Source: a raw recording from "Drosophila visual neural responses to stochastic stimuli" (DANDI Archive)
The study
The authors image neurons of the motion-detection circuit in the optic lobe of living Drosophila by two-photon microscopy during visual stimulation. They alter ion channel expression in single cell types to ask how input timing affects the speed tuning of the direction-selective T4 and T5 cells.

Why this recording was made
It is one of many, collected to measure the responses of individual cell types with and without manipulation. This is a female control fly with no manipulation listed. Mi4 neurons, inhibitory medulla inputs to T4, carry GCaMP6f (brighter when calcium rises; excitation 930 nm). One greyscale fluorescence panel. The clip is an excerpt (raw frames 5057-5836 of 10105), 195 frames over 0-59.69 s, each the average of 4 raw frames (about 0.31 s). Times assume 13 Hz; the series header says 3 Hz, taken to be an error. Averaging hides faster changes. Stored frames appear already motion-corrected, so black margins and jumps can occur; 1 px smoothing, fixed contrast, no bleaching correction. Horizontal stripes or uniform flicker are probably stray stimulus light. The stimulus during the clip is not stored; scale and orientation are unknown. The clip was not chosen for its content and may be uneventful.

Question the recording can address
Does Mi4 fluorescence change during this minute and, if so, where and when, and are changes local or shared across the field, as distinct from tissue movement or stray light?

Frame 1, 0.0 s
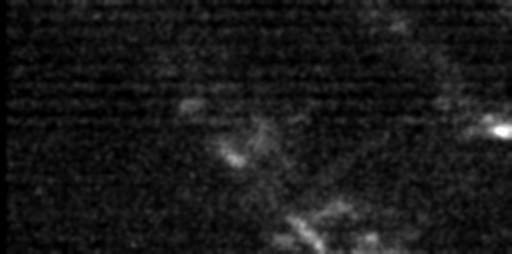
Mi4 neurons occur about once per column in the fly's medulla, so together they tile visual space. Earlier work shows that each Mi4 depolarises when its small patch of the scene brightens, with a slow, sustained response. It releases GABA onto T4 dendrites in layer M10, on the side reached first by motion in the null direction. Its lingering inhibition can then overlap the fast excitation from Mi1 and Tm3 and veto that excitation, so Mi4 kinetics help set the speeds T4 prefers. Here GCaMP6f reports calcium in unmanipulated Mi4 cells, a baseline against which flies with altered channel expression can be compared.

In this frame only a few Mi4 processes stand out: a very bright compact spot at the field's edge, a short elongated patch beside a dimmer tuft near the centre, and branching, streak-like neurites at the lower margin. These are probably arbors or terminals of separate columnar cells cut by the optical plane, though their layer cannot be assigned. One frame cannot tell high calcium from strong expression or better focus, so the bright spot is not yet evidence of activity. The stripes across the upper half are probably stimulus light rather than calcium, which suggests the fly is being shown a stimulus now.

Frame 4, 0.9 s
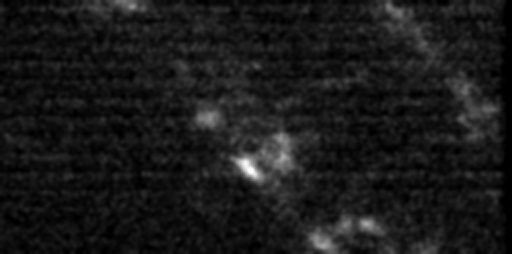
The Mi4 arbors are mainly being carried by brain movement, and no calcium response can be separated from it yet. The central elongated patch, its neighbouring tuft, the small spot beside them and the lower neurites all end up displaced in the same direction by similar amounts, as tissue moving together would be. The same shift takes the very bright process at the edge out of view, so its loss does not show falling calcium. In a living fly, muscle contractions or gut movements could probably cause such shifts.

The patch brightens, dims, then brightens again within a second, while the tuft and the spot also stand out more at the end and the tuft's outline becomes crisper. That shared sharpening suggests tissue moving into the optical plane, or less motion blur within the averaged frames. A shared calcium rise remains possible, but a Mi4 response would be more convincing if it lasted while the arbors stayed still and in focus.

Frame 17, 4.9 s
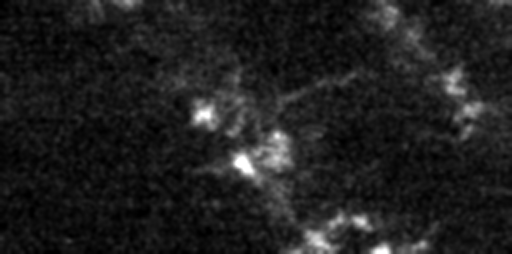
The Mi4 arbors brighten together late in this interval, a second or two after the visual stimulus probably changes, so this is a candidate calcium response. From about 2.8 s the fine stripes, which a steady, rapidly refreshed screen could produce, give way to broad bands, as slower light-dark flicker would. The central patch and tuft are weaker at 1.5-2.2 s and recover by 2.5 s. Between 3.7 and 4.9 s the spot then rises by about 70%, and patch, tuft, far chain and lower neurites rise less. The dark tissue between them does not follow, so stray light cannot explain this.

Light fluctuating over many columns would drive many Mi4 cells at once, and their slow, sustained responses would let the signal build up. Better focus is a weaker explanation, because the thin neurite and the tuft's clumps, probably varicosities, are already traceable at 2.5-3.4 s and the tissue barely moves during the later rise. One such rise cannot yet exclude a small change in depth.

The bright edge process returns by 2.2 s and slips out of view again as the tissue shifts, supporting the earlier reading that its loss was displacement.

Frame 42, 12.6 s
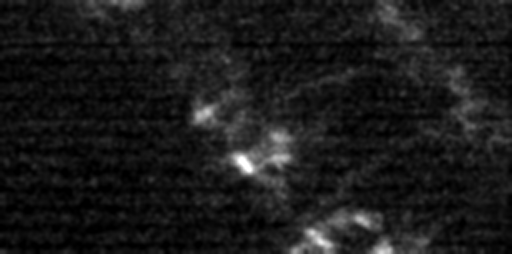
The Mi4 arbors first continue to brighten during the flicker, then lose brightness in two ways, one abrupt and one slow. The spot reaches its highest level so far at 6.8 s, about 40% above 4.9 s, and the loop beside it rises even more. Growth over several seconds, with the tuft's clumps and the thin neurite in view near the peak, suits a slow Mi4 calcium response to light changing over several columns.

At 7.4 s the spot, patch and tuft all drop by about a third within one 0.3 s step, and the far chain merges into a smooth band. That abrupt smearing marks tissue leaving the focal plane rather than a calcium fall. Patch and tuft recover fully by 8.3 s.

Fine stripes replace the bands from about 8 s, so the screen is probably steady again. The spot stays well above its early level until about 11 s, apart from a brief dip at 9.2 s, then falls to about half its peak at 11.7-12.6 s. The far chain fades too, while patch, tuft and thin neurite stay clear. Calcium declining in some columns could produce this, although the spot's changing outline allows a shift in depth or tilt.

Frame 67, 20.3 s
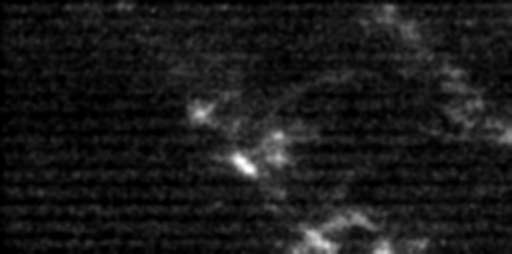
The Mi4 arbors repeat the slow rise seen during the first flicker period, which makes a stimulus-linked calcium response more likely. Broad bands replace the stripes from about 13.2 to 17.8 s. The spot is weak at 13.5-13.8 s, then climbs over almost 3 s to about 1.7 times that level at 16.6 s. The loop beside it nearly doubles and the far chain follows.

Movement is superimposed on this rise. At 13.8 s the patch and tuft blur, and around 15.4-15.7 s they dim again as the edge process enters view, yet the spot and loop keep rising. At 17.5 s everything smears for one step as the tissue shifts. The ring beside the spot at 16.6 s, which becomes a short streak at 17.8 s, shows that depth also changes. But the tuft is no sharper at 16.6 s than at 17.8 s, so focus alone explains the spot's maximum poorly.

After the stripes return, the spot declines over about 2 s, and the far chain smears again by 19.1 s. At 20.3 s the patch is bright while the spot is weak, much as at 12.6 s, also several seconds into a stripe period. That recurrence suggests unequal column responses, though a returning tissue position remains possible.

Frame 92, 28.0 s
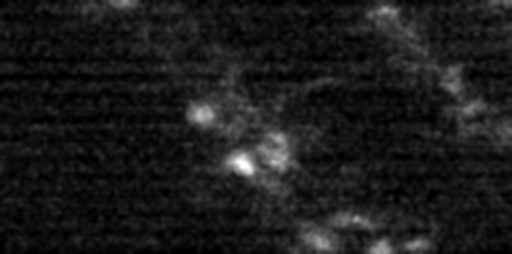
The Mi4 arbors pass through a deep shared fade caused mainly by tissue leaving the focal plane, then brighten again as flicker resumes. From 21.5 to 22.8 s the spot, patch, tuft, lower neurites and far chain all dim and smear, and the tuft nearly dissolves into haze. Falling calcium alone would not blur the outlines, although it could add to the dimming. By 24.0 s most structures are back along with the thin neurite.

Broad bands run from about 23 to 27.7 s. The spot climbs to a maximum at 24.9-25.2 s, about 50% above 24.0 s, with the loop rising alongside it, so a third stimulus-linked rise is plausible. It is then interrupted: by 26.2 s spot and patch have dropped by about 40% from their earlier highs, with the edge process entering view, as displacement would cause. At 26.8-27.1 s a small clump appears beside the spot and the far chain breaks into distinct beads, while brightness partly returns.

By 28.0 s the stripes are back, the patch is broader and the tuft looks ring-like, probably as the plane cuts different parts of these arbors. Movement therefore hides much of the calcium time course here, and a steady plateau is not visible.

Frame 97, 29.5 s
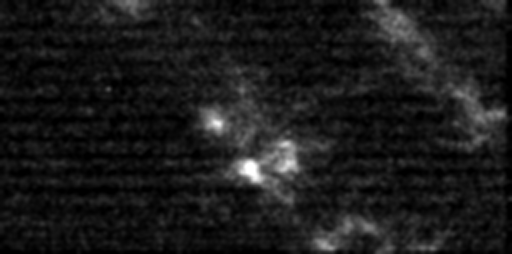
The Mi4 arbors are probably still moving through the focal plane, now switching between two views within about a second. At 28.6 and 29.2 s, the thin neurite, the loop beside the spot and a hooked neurite by the far chain are distinct; at 28.3 and 28.9 s they blur or nearly vanish. Mi4 responses are known to be slow, so repeated reversals this fast, with outlines changing too, fit movement better than calcium.

In the sharper views, fine processes bridge the patch and the tuft, so these may be parts of one Mi4 arbor rather than two columns, although overlapping neighbours could look the same.

By 29.5 s the tissue has shifted sideways together, the thin neurite has nearly gone and the far chain is smeared, yet the patch stays bright and becomes rounder. Sustained calcium could keep it bright, but so could a thick or strongly labelled process that spans more depth than the fine neurites.

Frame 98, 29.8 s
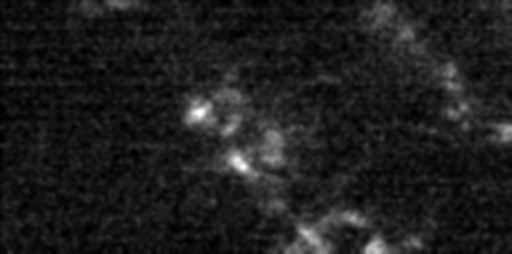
The Mi4 arbors shift sideways together within one 0.3 s step, and the imaging plane again cuts them at a different level. The loop and small clump beside the spot reappear, the far chain breaks back into beads, and the lower neurites brighten, while the tuft dims and loses its ring-like outline. The patch narrows back to an elongated shape. Opposite changes in neighbouring columns could in principle be local calcium signals, but they come with common displacement and new outlines, so a change in depth or tilt is the likelier cause.

The fine processes between patch and tuft were clear at 29.5 s but are barely traceable now, when other neurites are distinct. They therefore probably lie at a different depth from the loop, so the earlier note was wrong to tie them simply to sharper views. The patch's bright, rounded look at 29.5 s did not last either, which weakens the case for sustained calcium there.

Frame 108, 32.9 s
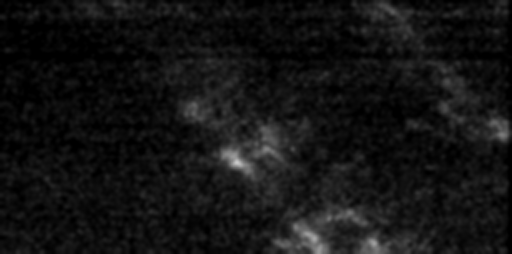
The spot brightens to a brief maximum and then loses more than half its signal in about two seconds, while the rest of the Mi4 arbors hold a fairly steady view. It peaks at 30.2 s with the loop beside it, falls quickly at first, and is down by about 60% at 32.3 s. From 30.5 to 32.3 s the thin neurite stays traceable, though fainter at 31.4 s, and fine processes again bridge patch and tuft. The patch dims and recovers to a local peak at 32.0 s.

Falling calcium in one column beside a column that holds its level could do this at a pace GCaMP6f can follow, during a stripe period when the screen is probably steady. Earlier stripe periods also ended with a weak spot beside a bright patch. The 30.2 s peak comes about two seconds after the flicker stopped, however, so it is not a simple response to that flicker. The spot also becomes rounder, another faint neurite appears near the lower arbors and the far chain smears, so drift in depth remains a real alternative.

By 32.9 s the tissue has shifted and the edge process returns. Patch and tuft now dim sharply, and the already weak spot only a little. A thin, distinct process crosses the dim tuft, pointing to a new depth.

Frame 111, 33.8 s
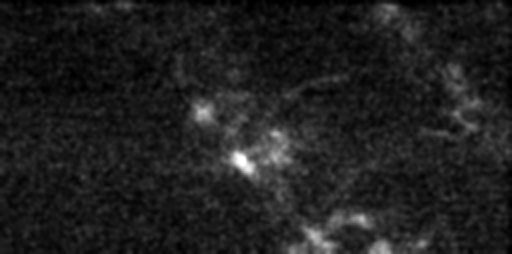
The Mi4 arbors return to a familiar view in under a second, so the drop at 32.9 s was mostly tissue displacement rather than a shared calcium fall. Spot, patch, tuft and lower neurites move together, and the edge process leaves view with them. By 33.8 s the thin neurite and the hooked neurite by the far chain are distinct again.

The arbors do not recover in step. The patch is already bright at 33.2 s, while the tuft is a broad haze without the fine process that crossed it. At 33.5 s the patch dims and broadens as the tuft opens into a ring and the far chain smears into a band. By 33.8 s the patch is compact and brightest, and the tuft is clumped. Separate columns could have different calcium signals, but a reversal this fast, with changing outlines, more likely reflects shifting depth or tilt. A slightly brighter background, probably stray light, may add to the rise. No sustained response is evident.

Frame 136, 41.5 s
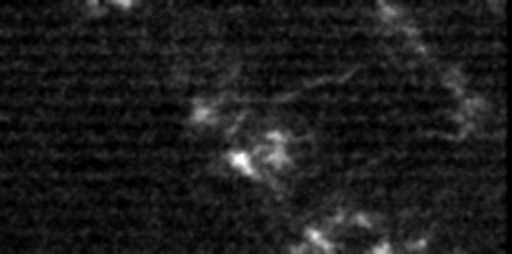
The Mi4 arbors respond weakly, if at all, in this flicker period, and movement breaks up the time course. The spot climbs by about half from 33.8 to 34.8 s, with a ring reappearing beside it, while the tuft spreads into haze and the thin neurite nearly vanishes. The ring and bright spot also coincided during the flicker at 16.6 s. That pairing could mark either a repeated calcium rise or a returning depth, and the hazy tuft keeps depth in play. By 35.7-36.6 s the spot has fallen back, and at 36.3 s patch and tuft dim with the edge process in view, pointing to displacement.

At 37.5 s the patch and lower tuft stay bright inside a dark gap in the stray light, so most of their signal is GCaMP6f fluorescence. Stripes return from about 37.8 s, probably with a steady screen. The spot then drops by about 40% by 39.1 s, to near its lowest levels, while the patch loses only about a fifth and the neurite remains traceable. This fits calcium falling after flicker, most clearly in the spot.

By 41.5 s the tuft's clumps, its bridges to the patch and the thin neurite are crisp together, so better focus probably explains the late gain.

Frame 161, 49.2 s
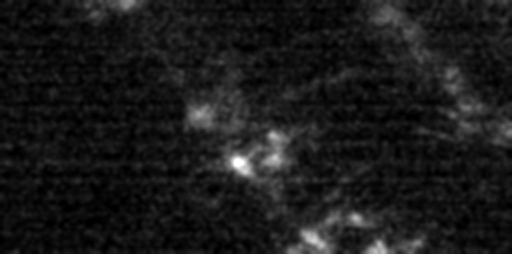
The Mi4 arbors go through one more shared loss and recovery, then brighten modestly over the flicker period. At 42.8 s the spot, patch, tuft and far chain fade and smear as the bright edge process enters view, again as tissue displacement would do. Most signal is back within about half a second, although the thin neurite becomes clear only at 45.5 s.

Broad bands run from about 43 to 47.7 s. The spot is bright at 44.3 s, weak again at 44.9-45.8 s, and reaches a further maximum at 46.8 s. Between 44.9 and 46.5 s the patch rises by about half and the tuft also gains, partly as the neurite sharpens, so focus contributes. The later spot rise, with patch and tuft already in view, is a weaker version of the seconds-long rises in earlier flicker periods and could be calcium. The lower neurites merge into an arch at 46.8 s, showing that depth still changes.

Stripes return at about 48.0 s without an immediate fall. Spot, patch and tuft even jump together at 48.9 s as the tissue shifts, then drop at 49.2 s. The edge process is partly visible at 48.0 and 49.2 s while the patch stays bright, so its presence alone does not mark a focus loss.

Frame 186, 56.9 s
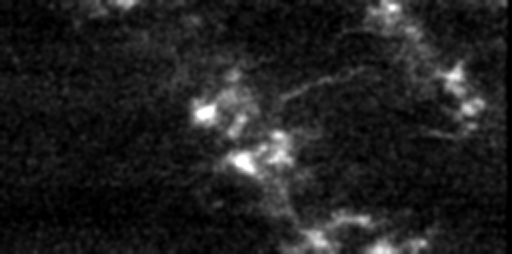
The Mi4 arbors end with one of their strongest shared brightenings so far, again late in a flicker period, and a calcium response is now the better explanation for much of it. At 50.2 s the patch and tuft are bright under stripes. By 52.9 s, as the bands begin, spot, patch and tuft have dimmed and the edge process is in view; the lower neurites stay distinct, suggesting tilt or uneven displacement. The spot doubles by 53.8 s, slips back, and at 55.4-55.7 s the arbors are weak and smeared.

From 55.4 to 56.9 s the spot then rises by more than 80% and the far chain doubles. Part of this is refocusing, because the thin neurite and tuft sharpen by 56.0 s. But the spot, loop and far chain gain another third or more between 56.0 and 56.9 s, with little displacement and while the surrounding tissue stays dark. The rise resembles those that peaked at 6.8 and 16.6 s, each several seconds after stripes gave way to bands. A shared rise recurring at this stimulus phase suits Mi4 cells driven across several columns.

The loop and a bridge between patch and tuft now appear together, weakening the earlier claim that they lie at clearly separate depths; calcium could also have lifted both above background.

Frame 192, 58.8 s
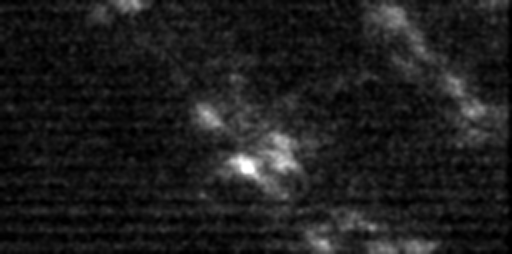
The Mi4 arbors first dim unevenly while their fine structure largely holds, then lose focus abruptly, so the interval probably contains two processes. Spot, loop and far chain stay near their maximum to about 57.5 s. By 58.5 s the spot has lost more than a quarter of its signal, and the loop and far chain about a third, yet the thin neurite and hooked neurite remain traceable and the patch stays bright. The decline begins as bands give way to stripes, when the screen probably becomes steady. Stray light is on average about as bright in both states and does not explain it. Calcium falling in some columns after the flicker is the likelier cause, at a pace GCaMP6f could follow. The spot's outline is already changing, however, so tilt could add to the fade.

At 58.8 s the spot becomes a dim, elongated smear, the loop and thin neurite nearly vanish, and the far chain merges into a band, as in earlier depth shifts. Before that, the spot had been clearly elevated for more than two seconds. This is long enough for a slow Mi4 response, although movement prevents its true duration from being measured.

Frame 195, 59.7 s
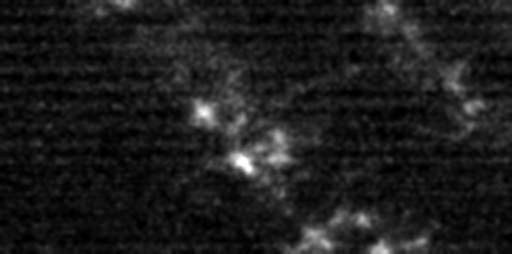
The Mi4 arbors come back into focus within about 0.6 s, so the sudden loss at 58.8 s was mostly tissue displacement. The spot is compact and brighter by 59.1 s, as the hooked neurite reappears. At 59.4 s the thin neurite and loop return, the tuft separates into clumps bridged to the patch, and the far chain breaks from a band into beads. This stepwise return suggests that the arbors re-enter the plane at slightly different moments, as changing tilt would cause. By 59.7 s the thin and hooked neurites are fading again while spot and patch stay bright.

The spot recovers only to about its level at 58.5 s, a quarter below that at 57.5 s, and the loop and far chain also remain well below their recent maxima. The slower decline therefore survives the return of focus, which supports falling calcium after the flicker. Across this minute, abrupt shared losses follow movement, but slower rises recur in the flicker periods and decline under the steady stripes. That timing points to a stimulus-linked Mi4 signal beneath the movement, although without a calcium-independent marker its size and duration remain uncertain.

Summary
Mi4 neurons, about one per medulla column, are known to depolarise slowly and persistently when their patch of the scene brightens. They inhibit T4 dendrites on the null side [PMC7069908], so their kinetics help set T4's direction and speed tuning. Here GCaMP6f reports calcium in unmanipulated Mi4 cells, and two processes are mixed. Brain movement causes abrupt fades, with smearing and displacement, notably at 7.4, 22.8, 26.2, 42.8 and 58.8 s. Beneath them, slower changes follow the stimulus light, which alternates about every 5 s between fine stripes (probably a steady, rapidly refreshed screen) and broad bands (probably slower light-dark flicker). During most flicker periods the spot, its neighbouring loop and the far chain brighten over seconds, most strongly to maxima at 6.8, 16.6 and 56.9 s, and they decline under the stripes. Averaged over six cycles, the spot is about 40% brighter late in flicker than late in the steady periods. This probably reflects a shared Mi4 calcium response.

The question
Yes, Mi4 fluorescence changes, and part of the change is probably calcium. Late flicker compared with late steady screen gives gains of about 50% in the loop, 40% in the spot and 35% in the far chain, but only about 20% in the tuft and 13% in the patch. Dark tissue does not follow, and the average stray light is nearly equal in both states. The thin neurite, a guide to focus, changes little. The spot's difference remains when only frames with small displacement are compared, and the arbors are no sharper at this phase. The response is shared across the field but uneven, and the third to fifth flicker periods are weaker than the first and last. Not every rise fits: the spot's peak at 30.2 s came two seconds after flicker stopped. Abrupt shared losses are movement. Without stimulus records or a calcium-independent marker, the size, duration and cause cannot be fixed, and some depth change linked to the stimulus cannot be excluded.

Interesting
1. The slow rises recur about every 10 s with the flicker, although the leaked light is on average no brighter than under the stripes. Mi4 calcium may therefore follow the fluctuations rather than mean light, perhaps because brightening raises calcium more than darkening lowers it. In another control fly with the same alternation, the arbors were also brighter, by roughly 10%, during flicker. Confidence is moderate for the link and low for the cause. Stimulus timing with a co-expressed red marker would test it.

2. The spot varies over seconds while the nearby patch often holds (10.2-12.6, 30.5-32.3 and 57.5-58.5 s). These sites could see different parts of the scene, or the patch could be less depth-sensitive; its brightest parts are also clipped in the display, hiding some of any rise. Confidence in a calcium difference is low to moderate. Receptive-field mapping and volume imaging of the unclipped signal would separate these.

3. Fine processes bridge the patch and tuft at 29.2, 41.5 and 59.4 s. They may be parts of one Mi4 arbor rather than two columns, which would affect how regions are assigned to cells. Confidence is low to moderate, since neighbours could overlap. Sparse single-cell labelling with a volume stack would test it.

